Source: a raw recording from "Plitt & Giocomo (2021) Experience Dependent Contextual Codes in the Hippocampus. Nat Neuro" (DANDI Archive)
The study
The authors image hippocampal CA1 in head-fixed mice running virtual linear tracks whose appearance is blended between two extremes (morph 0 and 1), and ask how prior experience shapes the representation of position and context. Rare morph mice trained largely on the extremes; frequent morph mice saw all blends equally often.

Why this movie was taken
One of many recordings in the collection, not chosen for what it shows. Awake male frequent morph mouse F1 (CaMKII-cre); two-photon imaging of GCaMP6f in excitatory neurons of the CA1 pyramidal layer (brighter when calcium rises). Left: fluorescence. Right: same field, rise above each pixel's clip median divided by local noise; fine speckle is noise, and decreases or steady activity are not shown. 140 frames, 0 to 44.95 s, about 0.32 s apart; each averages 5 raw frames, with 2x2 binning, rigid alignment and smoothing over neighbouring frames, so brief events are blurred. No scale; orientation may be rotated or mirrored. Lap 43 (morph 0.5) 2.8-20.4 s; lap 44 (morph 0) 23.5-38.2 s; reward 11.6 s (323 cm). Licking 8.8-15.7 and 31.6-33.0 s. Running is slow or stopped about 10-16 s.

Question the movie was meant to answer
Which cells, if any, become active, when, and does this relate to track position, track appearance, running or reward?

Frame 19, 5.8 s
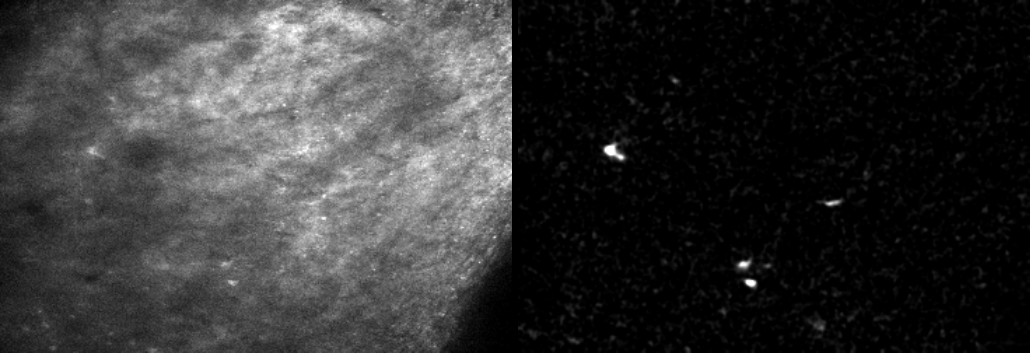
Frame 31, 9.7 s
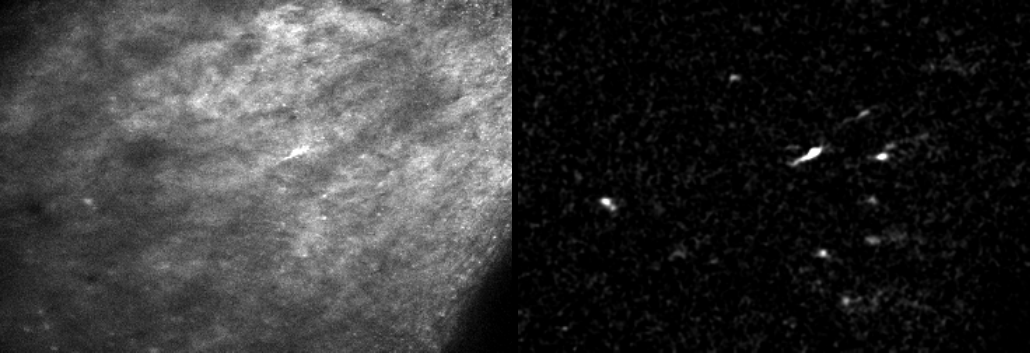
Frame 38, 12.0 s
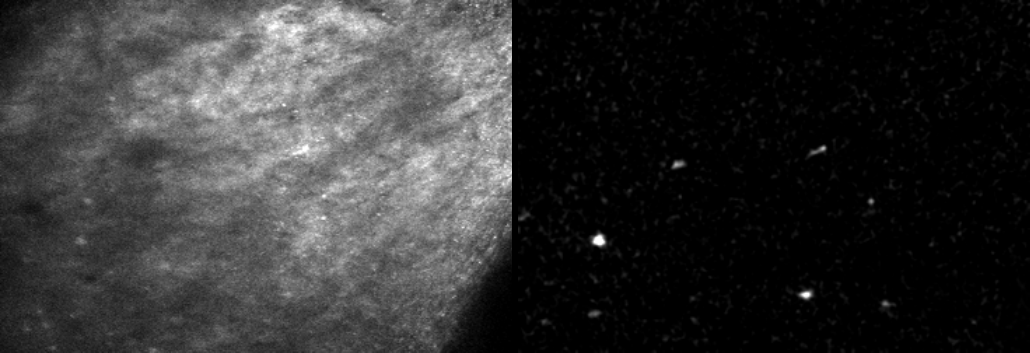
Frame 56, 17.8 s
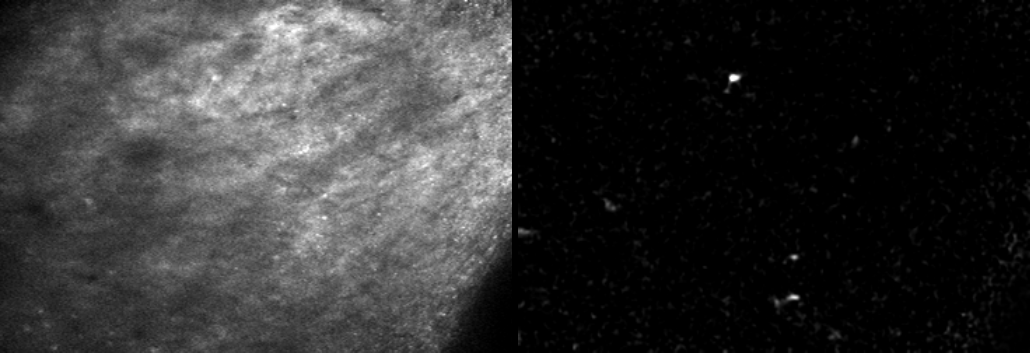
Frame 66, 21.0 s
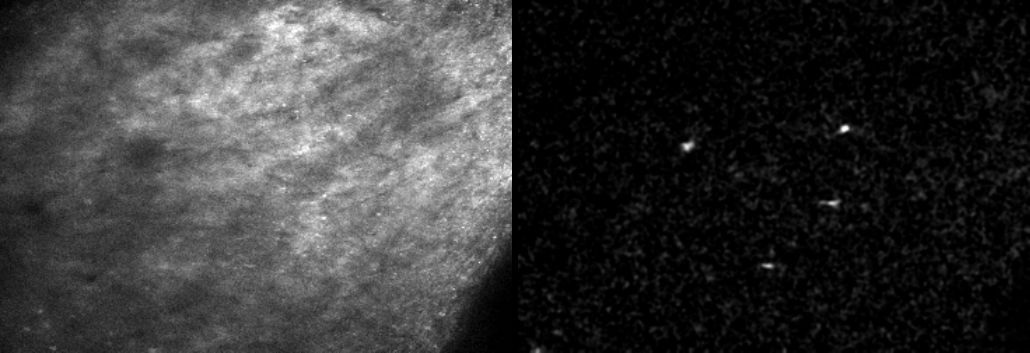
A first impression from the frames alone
A four-source sequence around the start of lap 43 returns in similar order after lap 44, but not around the start of lap 44. Seen in frames: the far-side cell is bright at 1.0-2.3 s. The lower cell follows at 2.3-3.6 s, and the edge source and a faint tilted source are present at 3.6 s. At matching sites the far-side cell returns at 38.5-39.8 s, the lower cell at 41.1-43.7 s (the long event), the edge source at 42.4 s and the tilted source at 42.4-44.0 s. The earlier notes linked only the far-side cell; the long-event cell appears to be the one that peaked near 3.6 s. The sampled frames from 20.4 to 24.3 s, around the start of lap 44, do not show this set. Inference: the gap between laps 43 and 44 lasted about 3 s, so an unlisted next lap could have begun near 41 s. The sequence would then belong to a transition or lap start, and its absence before lap 44 could reflect track appearance or the previous lap. Only some of the cells active at 1-6 s return; the two cells with thin processes and the strong cell of 5.8 s do not. Chance recurrence is therefore still possible. The tilted source also appears at 13.9 s, so it is not exclusive to these periods.

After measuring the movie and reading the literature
Four cells fire again; match may be chance
Four hippocampal cells that fired in turn around the start of one virtual-track lap fired again in the same onset order about 37-39 seconds later, but the second time no new lap was recorded, two other returning cells broke the order, and the match is no stronger than chance once the whole clip is searched.

Two tests the claim needs came out against it: order across all 6 shared sources (p=0.70) and a search over any pair of windows (p=0.20). A third, alignment to every lap of the session, cannot be run on a 45 s clip.

What is seen: in a head-fixed mouse's CA1, 4 of 4 named sources fire at 0.6-4.2 s and again at 37.8-44.3 s, within about a pixel of the same place, and 0 of 4 at 19.5-25 s. Half-max onsets run far, lower, edge, tilted both times. Peaks of lower and edge swap, and the far-to-lower interval grows from 1.3 to 3.2 s. The tilted source is faint in raw fluorescence and also fires at 13.6-14.6 s.

The lap-start reading fails. Position is blank at 40, 42 and 44 s and no lap 45 is listed. The far cell begins before lap 44 ends, and the rest fire in a gap of at least 6.7 s. Lap 44 has no listed reward; F3's unrewarded lap 21 was followed by an 11.1 s gap, and a later paper from this lab lengthened gaps after omissions or absent licks. A missed-reward pause is inferred.

Nor is the repeat clearly above chance. Of 122 sources 6 are active in both periods, against 6.6 expected; 5 return at a common lag, as in 22% of shuffles. Correlation at 38.8 s lag is 0.199, p=0.039 only for the window chosen afterwards. Gap against gap gives p=0.081; the start of lap 43 against the final gap gives p=0.024, uncorrected.

The chief rival is boundary or gap activity. In the five other movies 12 of 23 boundary pairs repeat, 6 of 6 in this mouse's other session, but 0 of 2 here. Three of the four sources peaked after lap 43 had started, which does not suit a pure gap response. Dependence on the previous lap is untested, and other movies conflict.

Processing: 5-frame averaging and 1-2-1 smoothing (about 0.3 s per frame) blur onsets, so gaps of 0.3 s between lower and edge are one frame. The right panel clips the brightest cells, and the clip median could hide steady firing; neither could place the same footprints at two times, and the left panel agrees. The 45 s excerpt, cutting off lap 42, is the main limit.

Lap-end and teleport-period CA1 activity is known from the same lab (PMC12229899), and short delay-onset sequences from PMC12343883. The source paper could not be opened. Aligning these sources to all lap ends, split by morph and reward, would settle it.

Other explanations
1. Partial repeat of lap-end / inter-lap-gap activity (about 40%). For: the lag of 38.8 s would put lap 42's end near -0.6 s, a gap of about 3.4 s, like the 3.1 s of the next gap (inference); boundary repeats in 12 of 23 pairs elsewhere. Against: 11 of 23 pairs and 0 of 2 here do not repeat; gap-only p=0.081 and the 20.4-23.5 s gap does not match (r=-0.03); 3 of 4 sources peaked at 3.2-3.6 s, after lap 43 had begun, but inside the gap the second time.
2. The reader's version: a lap 45 starting near 41 s (about 1%). Position is blank at 40, 42 and 44 s and no lap is listed after 38.2 s, although laps running past a clip's end are listed for sister movies. The far cell also turned on at 37.8 s, before lap 44 ended.
3. Gap activity that depends on the finished lap's appearance or outcome (about 6%). For: absent after lap 43 (morph 0.5, rewarded), present after lap 44 (morph 0, no listed reward); in F2 gaps after two morph-1 laps match (r=0.13, p=0.005), not those after morph 0.5 (r=-0.02, -0.03). Against: in the same mouse's other session gaps after morph 0.5, 0.25 and 0.75 all match; in R1 gaps after morph 1 and 0 match; in F3 only 1 of 3 pairs after morph-1 laps matches. Lap 42's morph and outcome are unknown.
4. Artefact (about 3%): see report; no sign of motion, drift or repeated frames.

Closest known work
Nearest: PMC12229899 (Sosa, Plitt & Giocomo 2025; opened at passages). Same: lab, VR, two-photon CA1; activity analysed through variable teleport periods, track-relative cells densest at track ends, reward-relative sequences extending sparsely into the teleport; teleport jitter 1-5 s, 5-10 s after omission or no lick. Differs: hidden-reward switches, GCaMP7f, no morphs, many laps.
PMC12343883 (opened at passages): CA1 time-cell sequences limited to the first few seconds of 10 and 30 s delays in rats; electrophysiology, memory task.
PMC9651951 (not opened; abstract): time cells after a trigger. PMC7229120 (not opened; abstract): splitter cells carrying prior trajectory, bears on rival 3.
Left as new: only possible dependence of gap sequences on the lap just finished, which is untested.

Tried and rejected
Artefacts: no duplicate frames, mean brightness 97-102. Neighbour contamination of the lower source: NMF gives one component at (226,263) with all its events. Display clipping: at peak 30% of the far and 68% of the lower source's pixels reach the display ceiling in the right panel, so the lower cell's peak and interval are approximate; the left panel repeats the result. Set overlap, common-lag count and six-source order: no excess. Start- and end-aligned boundaries in this movie: no repeat. Control: same-position correlation of laps 43 and 44 only marginal, r=0.05, p=0.053, so this short clip is a weak test; the shuffle does detect 12 of 23 boundary pairs elsewhere and an any-window repeat in 5 of 5 other movies (p<=0.01), but not in this one (p=0.20). Matching to the same mouse's other movie failed (translation correlation 0.094 at an implausible shift). F3's long unrewarded gap: its end-aligned window matches the previous lap end (r=0.23, p=0.010), with 2 sources shared of 8 and 9. All ten searches used.

